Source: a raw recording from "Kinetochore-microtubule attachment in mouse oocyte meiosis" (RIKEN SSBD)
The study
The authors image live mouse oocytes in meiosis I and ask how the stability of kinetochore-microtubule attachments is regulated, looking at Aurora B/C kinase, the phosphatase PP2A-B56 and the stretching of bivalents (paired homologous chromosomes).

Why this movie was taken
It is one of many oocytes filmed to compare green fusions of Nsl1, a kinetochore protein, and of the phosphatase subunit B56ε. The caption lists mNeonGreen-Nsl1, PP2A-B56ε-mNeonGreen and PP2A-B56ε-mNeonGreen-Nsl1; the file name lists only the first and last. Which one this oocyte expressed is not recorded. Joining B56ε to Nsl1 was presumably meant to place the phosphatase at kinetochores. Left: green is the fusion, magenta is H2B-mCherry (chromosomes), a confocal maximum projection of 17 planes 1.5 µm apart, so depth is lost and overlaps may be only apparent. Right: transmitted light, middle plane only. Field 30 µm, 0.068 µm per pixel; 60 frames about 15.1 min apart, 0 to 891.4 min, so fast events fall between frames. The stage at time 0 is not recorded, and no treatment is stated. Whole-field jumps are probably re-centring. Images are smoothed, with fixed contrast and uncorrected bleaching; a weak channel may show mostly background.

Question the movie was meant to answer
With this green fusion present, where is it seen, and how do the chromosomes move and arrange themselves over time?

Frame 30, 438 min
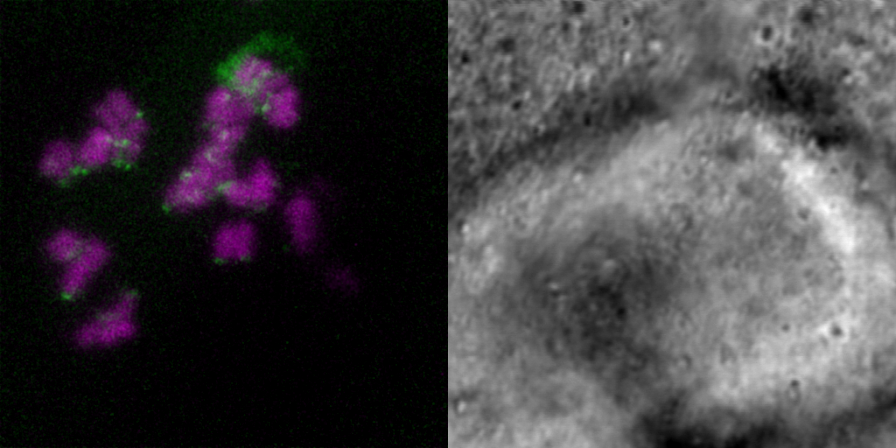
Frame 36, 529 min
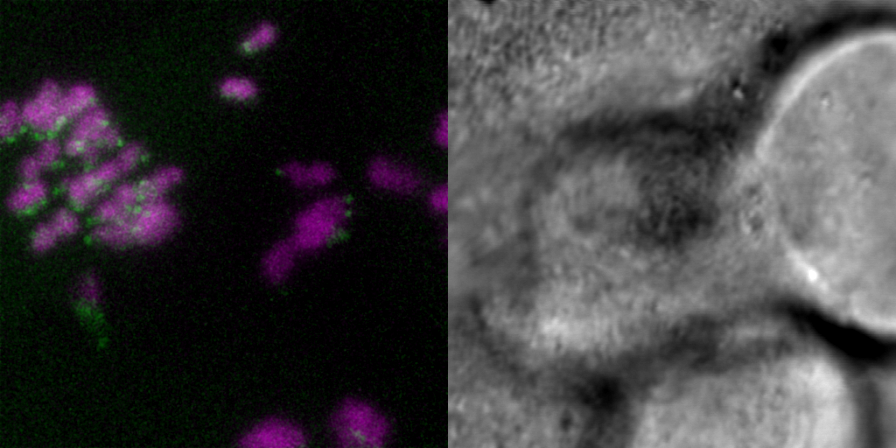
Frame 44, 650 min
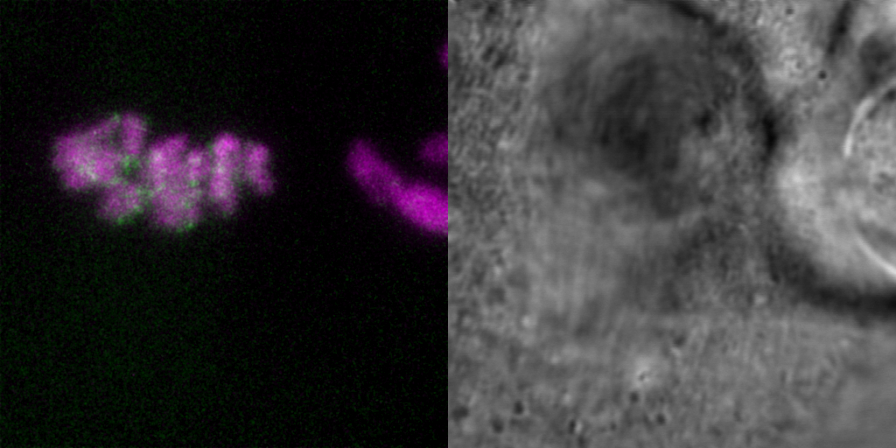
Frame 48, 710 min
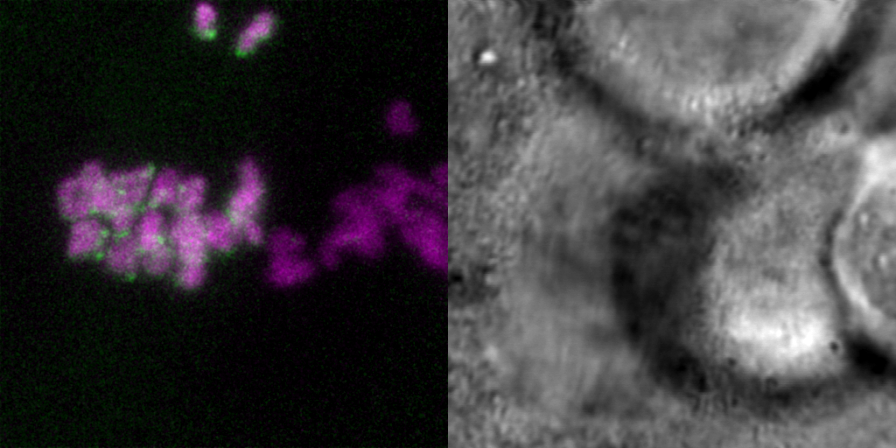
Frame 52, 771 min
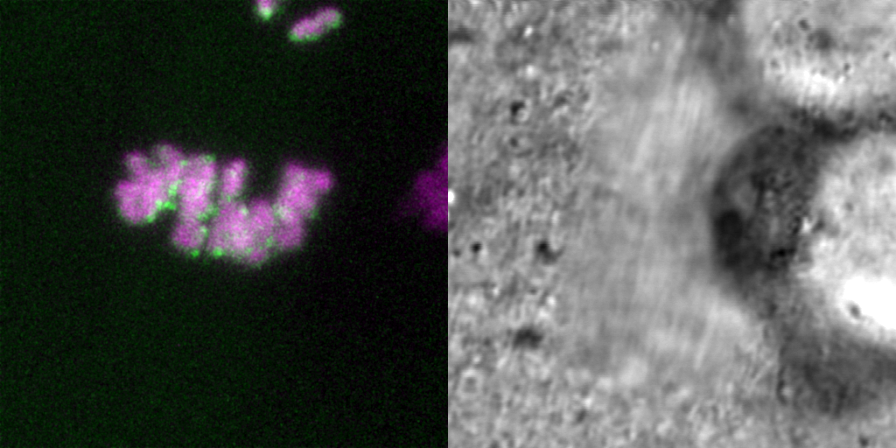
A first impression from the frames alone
A kinetochore fusion spreads along whole oocyte chromosomes in meiosis II but not along polar body chromosomes. Seen: meiosis I bivalents carry fusion only as tip foci. From about 529 min it also coats oocyte chromosome arms, rising until foci are partly masked. Polar body chromosomes of similar H2B brightness stay almost bare. My summary estimate was about a fourfold rise over surroundings on the display scale, against 1.6-fold for H2B. Inference: options are new chromatin binding sites in meiosis II (B56 with shugoshin or another chromatin partner), excess fusion from continued translation of introduced RNA saturating kinetochores, or a cell-cycle state the polar body does not share. Bleed-through from H2B is unlikely because of the polar body contrast.

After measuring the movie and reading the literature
Kinetochore label coats egg chromosomes in meiosis II
In two of four mouse eggs filmed, an introduced fluorescent kinetochore protein slowly spread from small dots over whole egg chromosomes after the first division; chromosomes in the discarded polar body stayed bare, but they had also lost most of the protein altogether, and the cause is untested.

What decides the cause could not be tested: the construct in each oocyte is unrecorded, and no translation block, dose series, receptor depletion or free mNeonGreen control exists among these movies.

What is seen is firm. In meiosis I the green fusion sits as dots at bivalent tips. After the first division the oocyte's chromosomes acquire a continuous green coat, in 2 of 4 movies (main and L27). Comparing points on and off the chromosomes at equal distance from the dots, the coat relative to H2B rises through meiosis II from 0.30 to 0.54 in the main movie and from 0.25 to 0.64 in L27. L5 shows only a weak signal, 0.125 to 0.146, and the dim 150118 movie shows none that grows.

In the main movie, 0 of 39 polar body observations exceed a ratio of 0.15, against 12 of 13 for the oocyte set and 24 of 27 for strays. H2B is similar, so leakage from that channel is excluded. These are repeated views of few objects, assigned by position and not blind; one coated stray overlies the polar body outline and its compartment is uncertain. Maximum projection could inflate the rise and hides depth, but isolated chromosomes are coated and polar body chromosomes in the same frames are not, so projection, smoothing or scaling did not create the contrast.

The contrast is less telling than it looks. Polar body chromosomes carry several-fold fewer detectable dots and lie in darker cytoplasm. They lack the fusion in general, so their bare arms do not show that binding sites are missing.

The two coating oocytes also share small nuclear dots, early anaphase and a bright midzone mass; the other two have large nuclear clumps and later anaphase. This suggests, as inference, that construct or expression decides. My preferred reading is slow ectopic loading of the fusion on chromatin. Several results pull against simple overflow: free green does not rise in the coating oocytes, L5 barely coats with far more free green, and in the main movie the strict test finds no significant rise in meiosis I. A binding site gained in meiosis II therefore stays open, although L27 begins to climb earlier.

The source paper could not be read beyond its abstract. Nearest opened work is PMC11870456, where overexpressed EGFP-BUB1 reaches oocyte arms, and PMC8967304, citing Sgo overexpression carrying PP2A there. What is left as new is the live time course of an Nsl1- or B56-type fusion in meiosis II. Its main use is as a caution that this label is not confined to kinetochores after meiosis I.

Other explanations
1. Chromatin receptor for B56 or the Mis12 complex (Sgo2 with Bub1-marked H2A, Repo-Man) gained in meiosis II, about 30%; can combine with the best explanation. For: in main the coat appears only after meiosis I in the strict test; B56 is known to bind such partners. Against: in L27 the signal already climbs in meiosis I (0.028 to 0.120); L5 is weak; no receptor marker imaged.
2. Cell-cycle state not shared by the polar body, about 12%. For: polar body chromatin clumps by frames 41-44. Against: loss of foci and cytoplasmic green there is enough to explain it. A coated stray overlying the polar body at frames 38-39, if truly inside it, would count against both this and the supply account.
3. H2B bleed-through, under 3%: 0 of 39 polar body observations show it at H2B about 0.21, nor do meiosis I bivalents at 0.5.
4. Projection, focus, crowding of foci or display scaling as the whole cause, under 5%: single isolated chromosomes are coated, the signal survives the equal-distance test, and polar body objects in the same frames do not show it. These effects could inflate the size of the rise.
5. Any free mNeonGreen fusion sticking to meiosis II chromatin, about 3%: L5 has abundant free green and little coat. A free mNeonGreen control is not available.

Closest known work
Nearest opened: PMC11870456, overexpressed EGFP-BUB1 in mouse oocytes goes to kinetochores and arms, and high BUB1 spreads H2ApT121 and SGO2 along arms. Same: an excess kinetochore protein on oocyte arms. Differs: BUB1, studied for its effect in meiosis I, no time course of growing coat.
PMC8967304 (opened): its discussion cites reports that forced Sgo overexpression in oocytes carries SGO and PP2A to arms. Same: PP2A on arms after overexpression. Differs: no Nsl1 or B56 fusion, no live polar body comparison.
PMC5612927 (opened): Sgo2-PP2A-B56 is at the centromere in meiosis II; no arm coat in passages read.
PMC4703885 (opened): Repo-Man, chromosome scaffold, binds PP2A-B56 under Cdk1; possible receptor, not oocytes.
PMC7072534 (opened): PP2A-B56 review; no arm coat found.
PMC7253481 (opened): upregulated factors in MII cytoplasm, RNA injection methods; no arm coat in passages read.
PMC5101189 (not opened, abstract): Mis12 complex, CENP-C and Aurora B.
Left as new: the live time course for an Nsl1/B56-type fusion in meiosis II, in 2 of 4 oocytes, and its loss from the polar body.

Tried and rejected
- Bleed-through: rejected, 0 of 39 polar body observations.
- Blur from crowded foci: rejected as full cause by two distance tests.
- Missing frames: main 0, L5 1, L27 5, L2 1, skipped.
- My own claim of a weak meiosis I rise in main: withdrawn after the strict test; kept for L27.
- My claim that L5 shows no coat: narrowed to weak coat, with a marginal rise.
- Free pool as sufficient cause: rejected by L5.
- First whole-field ratio mixed compartments (dips at 604-634 and 695 min), replaced by per-object values.
- Arm excess relative to focus height reaches 2.5 in main and L27, but coat raises the local baseline, so I do not read it as kinetochore loss.
- Not settled: compartment of each stray, since transmitted light is one plane.
- Searches found no report of this fusion on arms.

